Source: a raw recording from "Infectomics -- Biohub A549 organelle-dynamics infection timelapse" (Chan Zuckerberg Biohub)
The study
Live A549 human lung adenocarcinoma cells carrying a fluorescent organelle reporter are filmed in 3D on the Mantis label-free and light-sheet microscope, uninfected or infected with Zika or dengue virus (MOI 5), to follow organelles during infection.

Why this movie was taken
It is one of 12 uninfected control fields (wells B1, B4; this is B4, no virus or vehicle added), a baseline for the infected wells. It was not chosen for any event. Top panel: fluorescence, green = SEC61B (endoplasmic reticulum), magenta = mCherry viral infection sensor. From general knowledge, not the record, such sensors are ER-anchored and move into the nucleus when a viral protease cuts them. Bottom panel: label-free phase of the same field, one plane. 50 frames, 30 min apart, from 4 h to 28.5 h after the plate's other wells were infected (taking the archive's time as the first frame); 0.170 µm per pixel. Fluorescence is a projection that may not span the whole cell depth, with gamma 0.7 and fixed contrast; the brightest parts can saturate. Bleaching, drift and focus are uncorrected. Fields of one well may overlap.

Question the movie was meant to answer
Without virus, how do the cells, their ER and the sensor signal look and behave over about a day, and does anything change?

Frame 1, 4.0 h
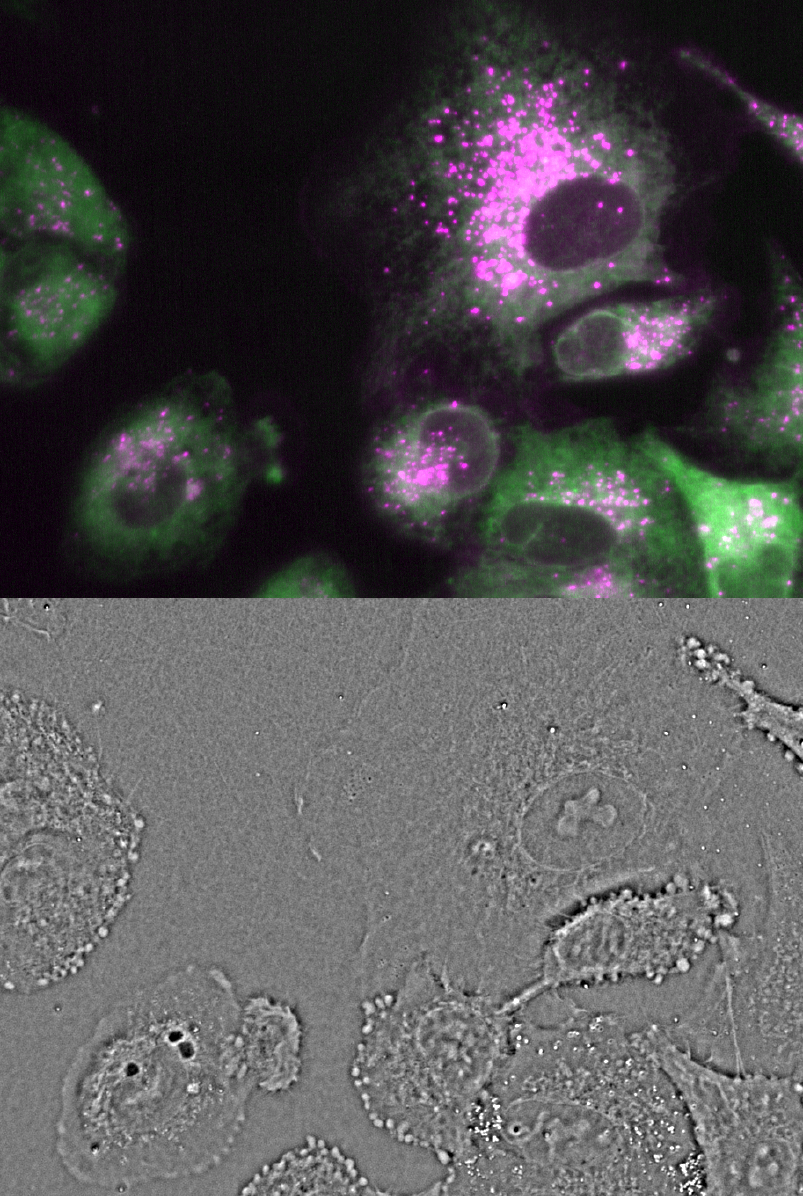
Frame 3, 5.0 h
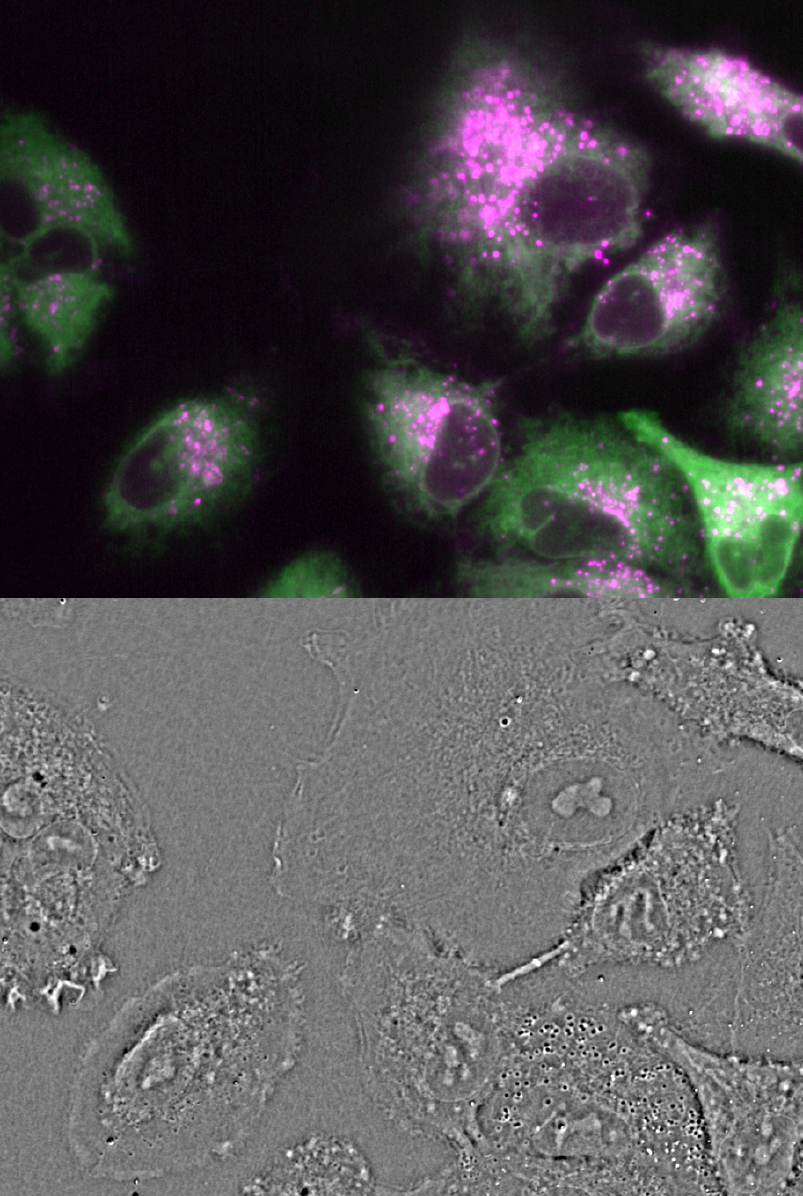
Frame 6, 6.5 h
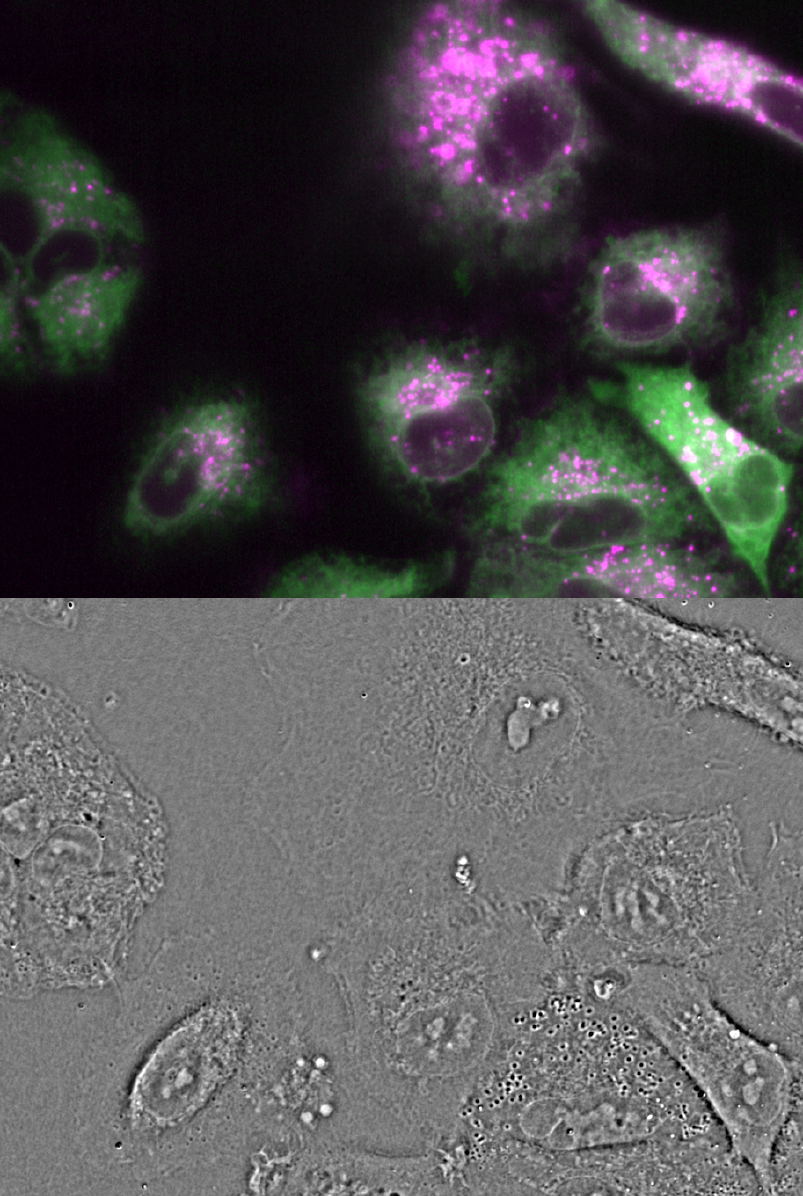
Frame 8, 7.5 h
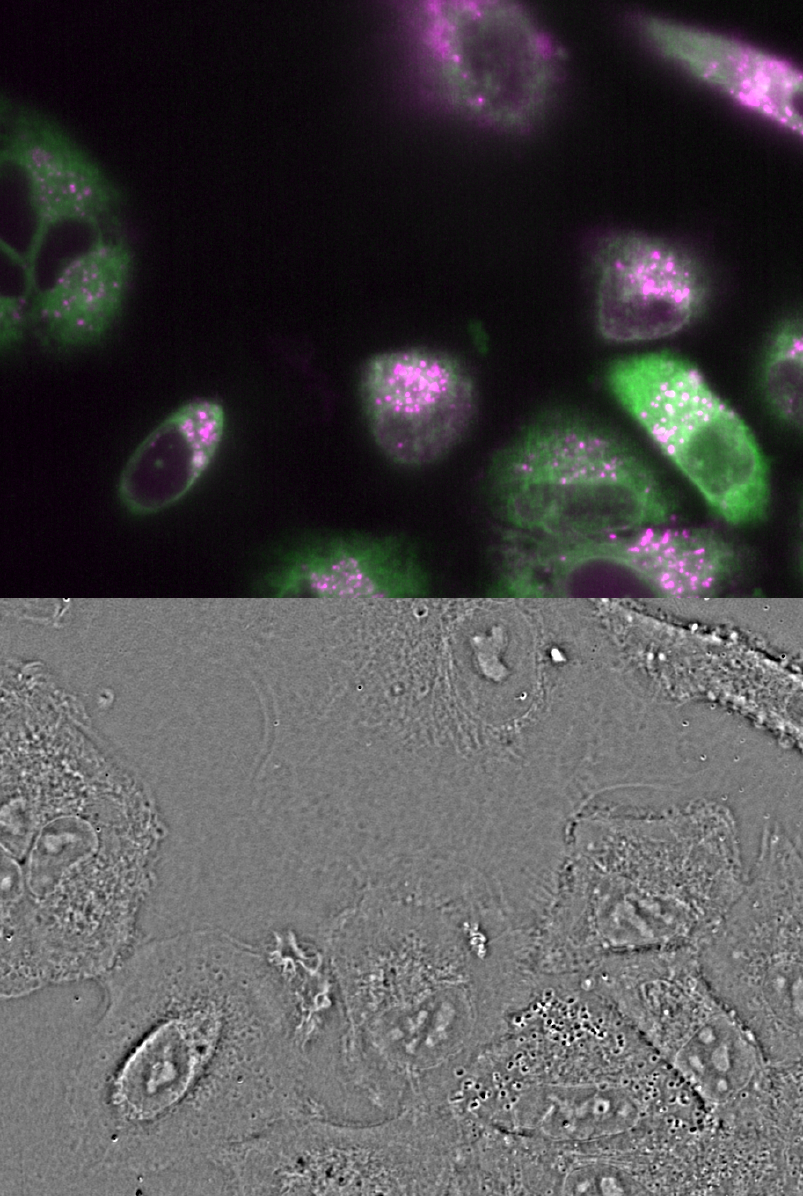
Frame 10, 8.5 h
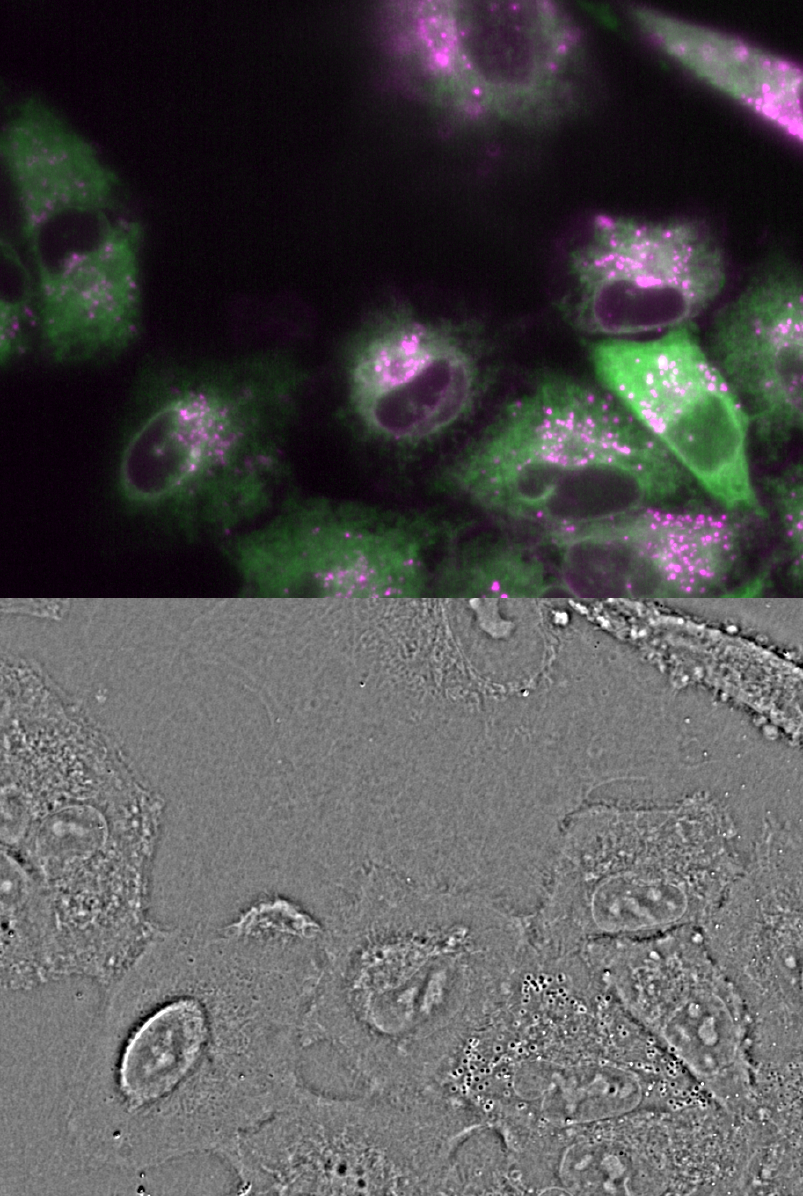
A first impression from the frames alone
A faint mCherry pool appears where there is little SEC61B, in ruffles, fibres and nuclei. The sensor is expected to be ER-anchored. Faint mCherry without matching SEC61B appears in ruffles around 10.5 h, apparently in thin fibres crossing the open gap around 19 h, and as a haze in most nuclei. According to the summary, nuclear mCherry is relatively higher than nuclear SEC61B. One explanation would cover all three sites: a small soluble or plasma-membrane mCherry pool in uninfected cells, from leaky cleavage, incomplete ER insertion or protein turnover. Such a pool would set the floor of the infection assay. Red autofluorescence, camera offset or display scaling could mimic it.

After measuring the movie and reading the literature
Some infection sensor lies outside the ER
In uninfected cells some of the red infection sensor appears where the ER marker is very weak, in four of four ruffles picked and in one set of retraction fibres, and it reads above the ER marker over most nuclei; why it is there was not tested.

The cause could not be tested: that needs a surface dye, a lysosome marker, FRAP or a blot for free mCherry. What is seen is narrower.

In uninfected A549 cells some mCherry sensor lies where SEC61B is very weak. Four of four ruffles picked, in three of three sensor movies (one dengue-infected), are red at about four to ten times background, while SEC61B rises only slightly, though it rises in all four. They were picked because they were red, so this is not a rate. In one movie and one frame (19.0 h) thin red fibres cross a gap with no SEC61B contrast. Phase shows similar fibres by eye; the automatic match was weak.

Over nuclei, red relative to the surrounding ring exceeds SEC61B in about 158 of 161 nucleus-frames here and 69 of 70 in a second field of the well, from repeated frames of few cells. It does not rise over the day here. Its median is 56-98, against 405 in one dengue field.

Could imaging produce this? Autofluorescence and bleed-through cannot be the main cause: one sensor-free movie has 1-2 units over nuclei. Its red ratio is also high, so level rather than ratio carries the argument. The black point may hide faint SEC61B in fibres. The projection mixes light from above and below nuclei, and nuclear red follows ring red (r 0.91). The estimate that half exceeds haze assumes both colours share a vertical distribution, which was not shown.

The first reader offered one soluble or plasma-membrane pool for all sites. A surface pool is the likeliest cause of ruffles and fibres (about 60%, inferred), because thin fibres should hold little soluble protein. An edge signal in one cell is ambiguous: SEC61B peaks there too, with a 0.3 µm offset in one frame and none in the next. That same cell shows no clear nuclear excess. Nuclear red may come from membrane above and below, from haze and puncta, or from a soluble pool. The one division examined did not separate these, since both colours fell and recovered together.

The record does not report this and no paper on the archive was found. The nearest opened paper, FlavER, describes ER localisation in uninfected cells and uses a transferrin-receptor anchor; this sensor's anchor is unknown. Tagged emerin and bare membrane anchors are known to reach the surface or lysosome, and a resting nuclear reading is known in another sensor. This is assay characterisation of a known kind.

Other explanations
1. One soluble pool (leaky cleavage, free mCherry) at all three sites: about 25%. For: nuclear excess over SEC61B-scaled haze in most nuclei; ruffles are cytosol-filled. Against: bright thin fibres (1 frame).
2. Surface sensor plus a soluble nuclear pool: about 30%, overlapping the best explanation. The one mitosis examined is inconclusive: red at the nuclear site fell 78 to 40 at metaphase and rose to 109 in daughters, but SEC61B fell 19 to 11 and rose to 32-34.
3. Out-of-focus cytoplasm and puncta over nuclei: certainly contributes (nuclear vs ring red r 0.91); since SEC61B need not have the same vertical distribution, it could account for more of the nuclear excess than estimated.
4. Autofluorescence, green bleed-through or offset as main cause: under 3%, from one sensor-free movie.
5. SEC61B present but hidden by the black point: possible for fibres; not for ruffles, where green was above it and rose only slightly.

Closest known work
Nearest: PMC9640912 (opened, passages): FlavER, an ER-anchored NLS reporter cut by dengue protease, with a transferrin-receptor anchor. Same: sensor type, dengue-driven nuclear entry, no rise in mock cells. Differs: it describes ER colocalisation in uninfected cells; passages read do not describe surface or fibre signal. Whether this sensor shares the anchor is unknown.
PMC11203561 (opened, passages): PLpro-ERNuc, resting nucleus/cytoplasm ratio 1.20 by its measure; notes that confocal lowers nuclear background by removing out-of-focus light. Differs in virus and anchor.
PMC12393879 (opened, passages; preprint PMC11785080 search only): tagged emerin and isolated emerin and LAP2beta anchors leave the ER for plasma membrane or lysosome. Same: proposed route; differs: not a viral sensor.
Left as new: only the description of red signal in ruffles and fibres for this archive's sensor.

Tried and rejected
First nuclear segmentation gave no output, repeated at half size. First mitosis script crashed, redone; mitosis looked by eye like release of a soluble nuclear pool, rejected because SEC61B changed in parallel. mCherry-phase ridge correlation weak and not used. Boxes meant to be ER-free in the edge cell contained SEC61B (73-141), so they were dropped. My earlier wording that red is flat across that cell's nucleus and cytoplasm was wrong and is withdrawn. Not done: blind scoring of phase-identified ruffles, ruffles in sensor-free cells, lamella thickness, bleaching correction.

